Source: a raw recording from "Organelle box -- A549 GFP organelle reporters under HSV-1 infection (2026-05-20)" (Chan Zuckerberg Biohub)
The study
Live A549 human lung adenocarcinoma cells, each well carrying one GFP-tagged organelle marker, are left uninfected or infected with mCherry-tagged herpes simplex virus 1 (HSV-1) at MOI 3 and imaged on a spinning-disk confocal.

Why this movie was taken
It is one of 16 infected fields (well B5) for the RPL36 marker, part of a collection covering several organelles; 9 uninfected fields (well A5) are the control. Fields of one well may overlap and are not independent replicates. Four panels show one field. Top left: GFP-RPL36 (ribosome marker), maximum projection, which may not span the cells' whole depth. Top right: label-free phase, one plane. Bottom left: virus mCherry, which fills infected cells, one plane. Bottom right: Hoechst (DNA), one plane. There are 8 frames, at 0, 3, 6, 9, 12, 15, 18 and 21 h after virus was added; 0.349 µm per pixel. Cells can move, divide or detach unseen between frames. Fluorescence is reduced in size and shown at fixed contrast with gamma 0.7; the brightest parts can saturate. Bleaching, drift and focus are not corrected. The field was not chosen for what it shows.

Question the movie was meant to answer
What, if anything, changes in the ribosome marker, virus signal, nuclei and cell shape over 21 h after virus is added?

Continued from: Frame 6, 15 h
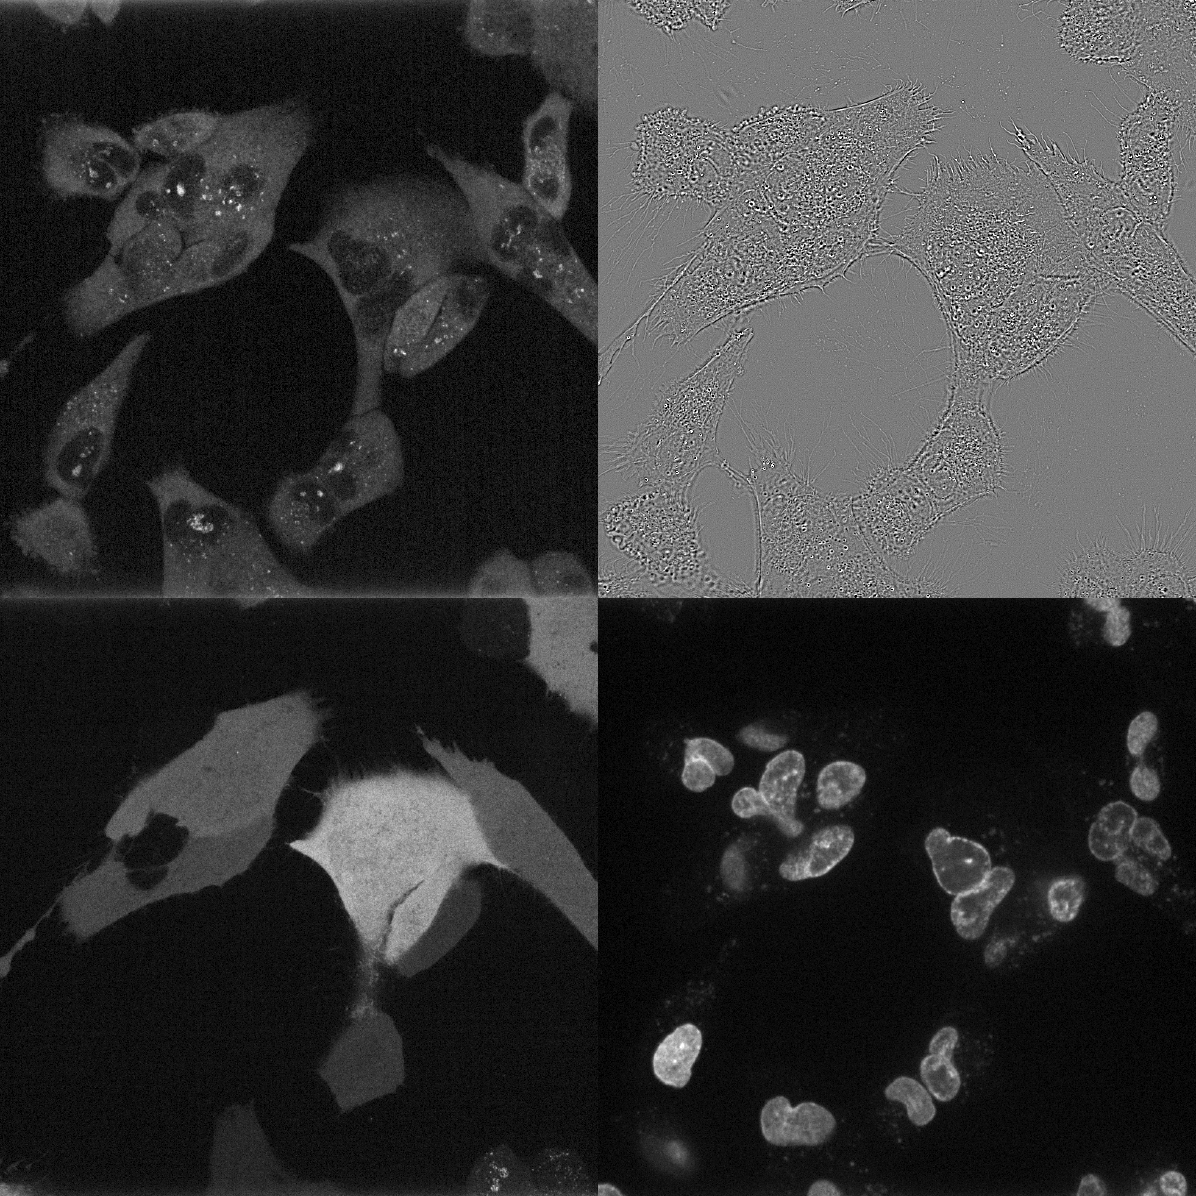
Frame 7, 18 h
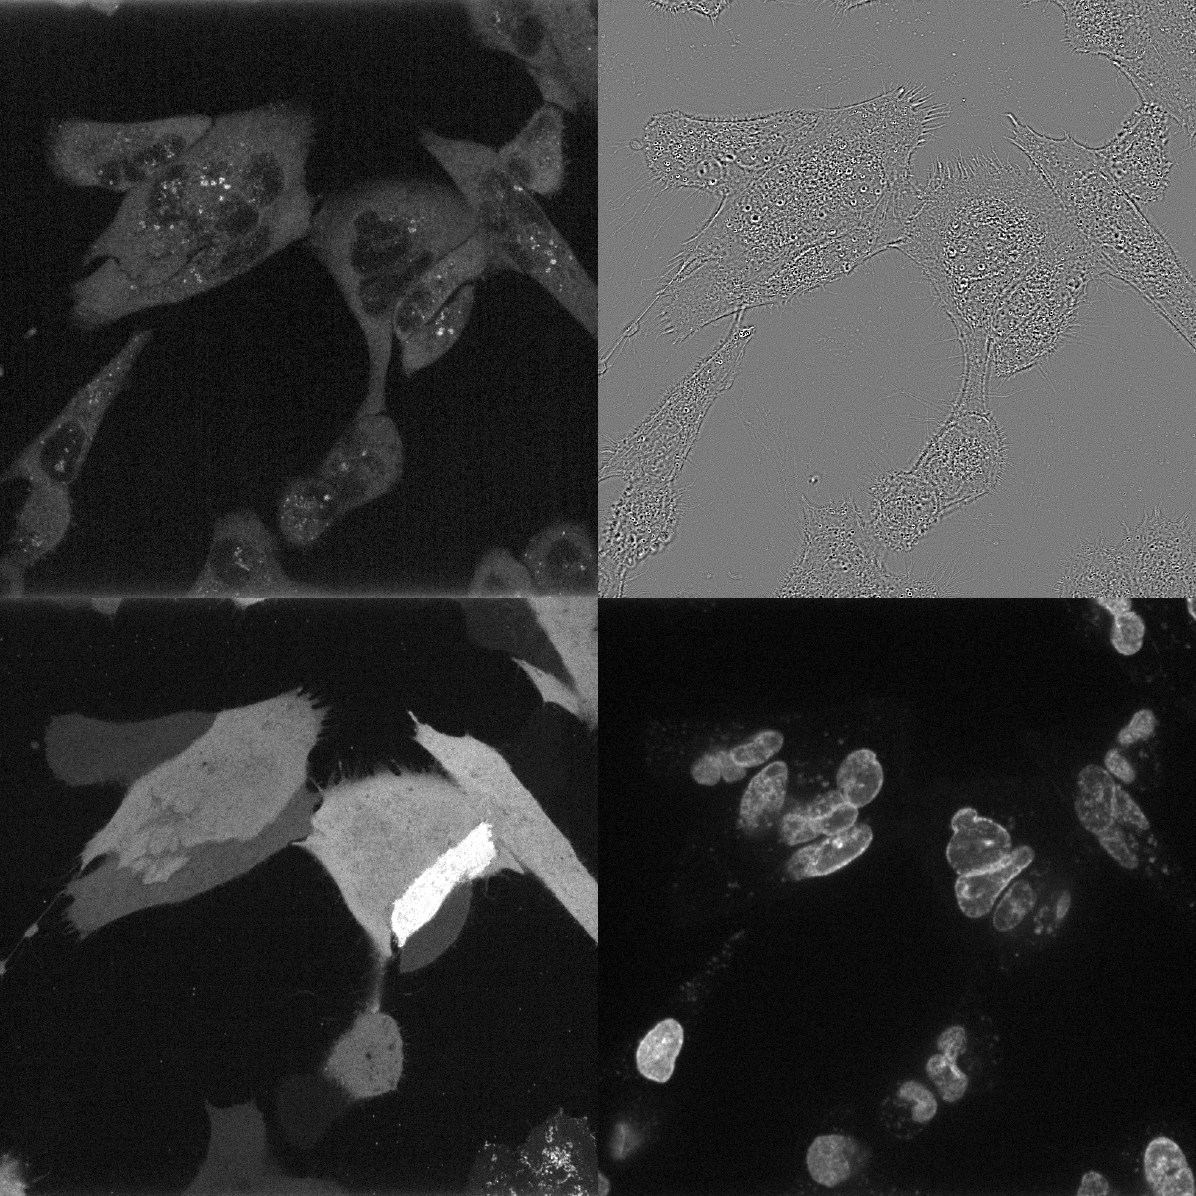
Viral gene expression is intensifying in newer infections while levelling off in the first. mCherry climbs in the left, right-hand and tethered lower cells, and appears in the upper-left cell and, very faintly, in the cell beside the tethered one and in a small upper-right cell. The central body has stopped brightening and looks slightly dimmer, perhaps from plateaued synthesis, thinning or bleaching.

The neighbour beyond the cleft has at least doubled to saturation with a sharp edge while the central body did not brighten, so the two are separate cells that overlap without sharing cytoplasm. Abrupt brightness steps in the left group likewise indicate cells that have not shared cytoplasm. There, the brighter cell's ragged border now covers much of the former dark patch, probably by spreading over it. Fine mCherry specks are becoming frequent in cell-free areas, possibly shed fragments or viral particles.

In these infected cells, Hoechst traces rims around pale nuclear interiors and nucleolar RPL36 is largely gone, while cytoplasmic RPL36 and bright puncta persist. The mCherry-dark cell at lower left keeps DNA-filled chromatin and a nucleolus, but its RPL36 has also dimmed, so bleaching or focus may explain part of the loss.

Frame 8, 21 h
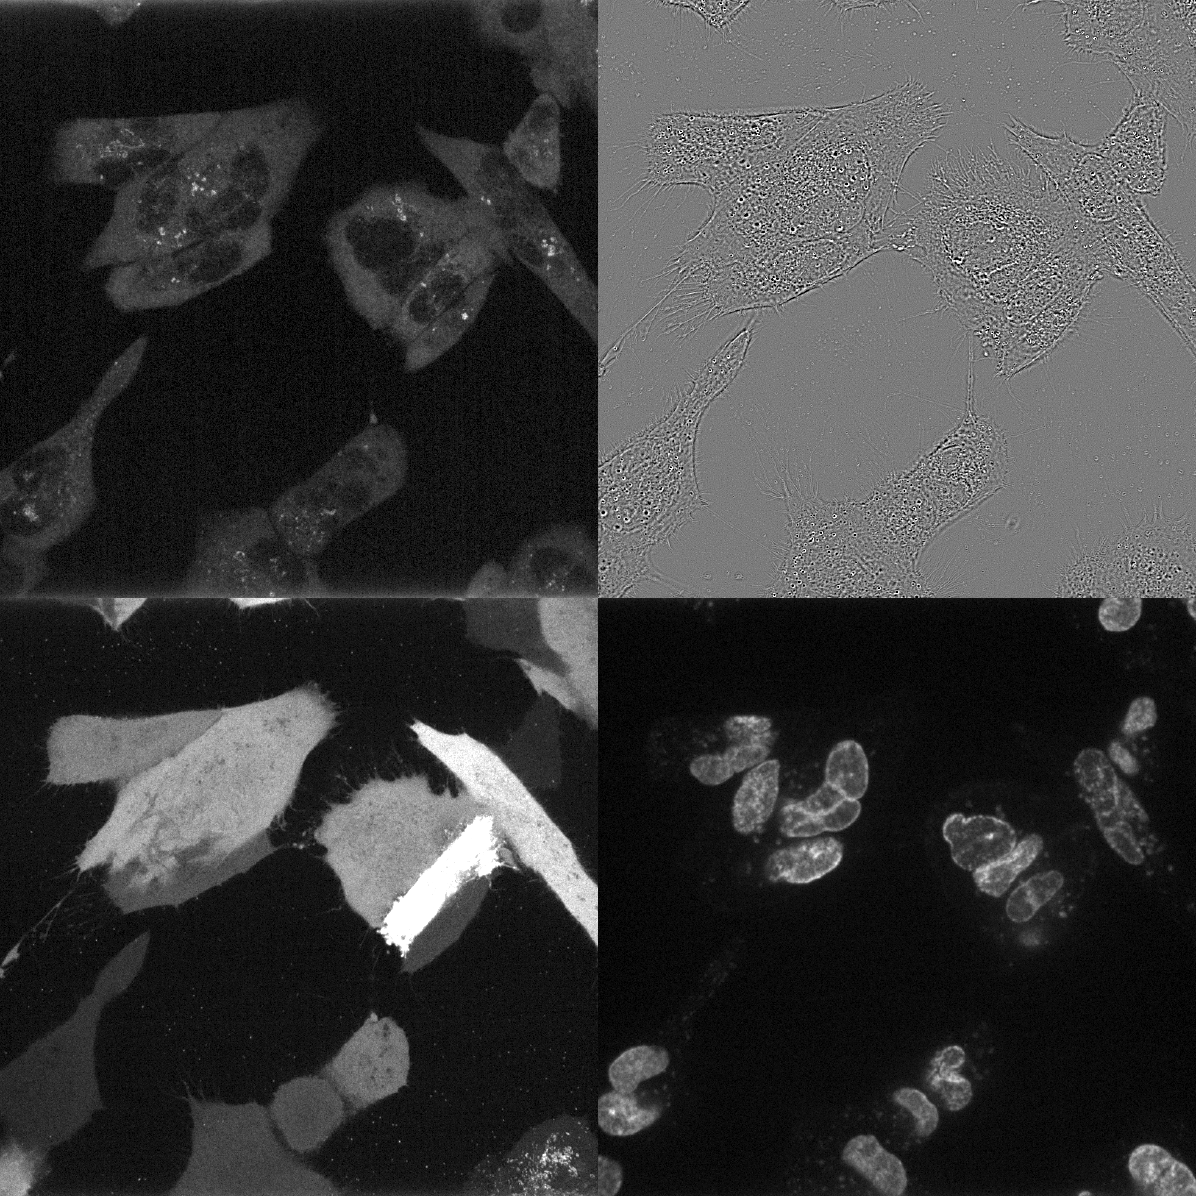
Viral gene expression has now reached every cell body in view, including those that lagged. The upper-left cell brightens strongly, the elongated right-hand cell nears saturation, faint mCherry newly fills the lower-left cell, and the small upper-right one rises further. The central body stays on its plateau. Late starters may be slow primary infections or secondary spread; the frames cannot separate these.

The lower-left cell's compact, DNA-filled nucleus appears replaced by paler, indented nuclei with patchy chromatin, though movement makes the match uncertain. Its dimmer RPL36 at 18 h may therefore have partly reflected infection below detection, not only bleaching or focus. Elsewhere nucleolar RPL36 remains largely lost while cytoplasmic signal persists, consistent with ribosomes outlasting their assembly sites.

The central body has pulled in its margins, leaving retraction fibres and reducing its tether to a thin strand, so adhesion is weakening without evident lysis here. The mCherry specks in cell-free areas have more than doubled since 18 h, so release of viral particles or shedding of cell fragments probably continues.

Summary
RPL36 joins new large ribosomal subunits in the nucleolus and then serves in cytoplasmic ribosomes, so its marker follows both assembly and stock. From 0 to 3 h, the cells kept bright nucleolar RPL36, DNA-filled nuclei and a spread, motile sheet. Viral expression became barely detectable at 6 h in one central body with two nuclei, probably two cells that fused after 3 h; it was strong there at 9 h, followed in neighbours from 12 h, and reached every cell body in view by 21 h. Chromatin withdrew to rims and partitions around pale chambers, probably viral replication compartments, which are unlabelled here but known to push host chromatin to the nuclear edge (PMC6832731). The central body lost nucleolar RPL36 by 12 h; the left and right-hand cells lost most of theirs between 12 and 15 h. Cytoplasmic RPL36 dimmed but persisted, suggesting that existing ribosomes outlasted their assembly sites; similar dimming without virus means it need not be a viral effect. Cells retracted from about 6 h, leaving adhesion fibres, yet most stayed attached without evident lysis. Late starters may have been slow primary or secondary infections.

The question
All four features changed. RPL36 left compact nucleoli (clear at 6 h, absent centrally at 12 h, largely lost by 21 h): bright nucleolar signal fell about 64 %, against 10 to 26 % in two uninfected fields. The cytoplasmic pool near nuclei fell about 36 %, within or close to the 21 to 39 % fall without virus, so bleaching or culture could explain it. Virus signal rose from undetectable at 0 and 3 h to bright, with cells starting hours apart. Nuclei gained rims and pale chambers, best seen at 12 and 15 h and not developing in controls. Cells pulled in: cover fell from about 85 to 39 %, including around mCherry-dim cells, while uninfected sheets closed to about 95 %. A second infected field showed the same nucleolar loss and retraction, so attribution to HSV-1 is good for nucleoli, nuclei and retraction. It remains limited by one well per condition and by cells that are hard to track across 3 h gaps.

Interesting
First, chromatin displacement may precede nucleolar loss: at 12 h some left-group nuclei had chambers or rims but kept nucleolar RPL36, which fell by 15 h. Compartments might disrupt nucleoli, or viral proteins might act on both; HSV-1 redistributes several nucleolar proteins, some through UL24 and some without it (PMC3019417). Confidence is moderate; test with labelled ICP8, fibrillarin and nascent rRNA at shorter intervals, with and without a viral polymerase inhibitor.

Second, the earliest expresser may be a syncytium. Its two nuclei lay in separately bounded cells at 3 h, then shared even mCherry at 6 h and nearly equal Hoechst brightness at 9 h. Overlapping cells remain possible, and sharp mCherry steps elsewhere argue against general fusion. Confidence is moderate; test with membrane labels, z-stacks and photoactivated cytoplasmic protein.

Third, perinuclear RPL36-channel puncta stand out more as nucleoli fade, but they do not become more numerous: their density falls about as much in uninfected fields. Many early ones also show in the mCherry channel, so autofluorescence is likely; late ones could still include lysosomal ribosome turnover or displaced nucleolar material. Confidence in a viral response is low; test with LAMP1, untagged controls and autophagy-deficient cells.

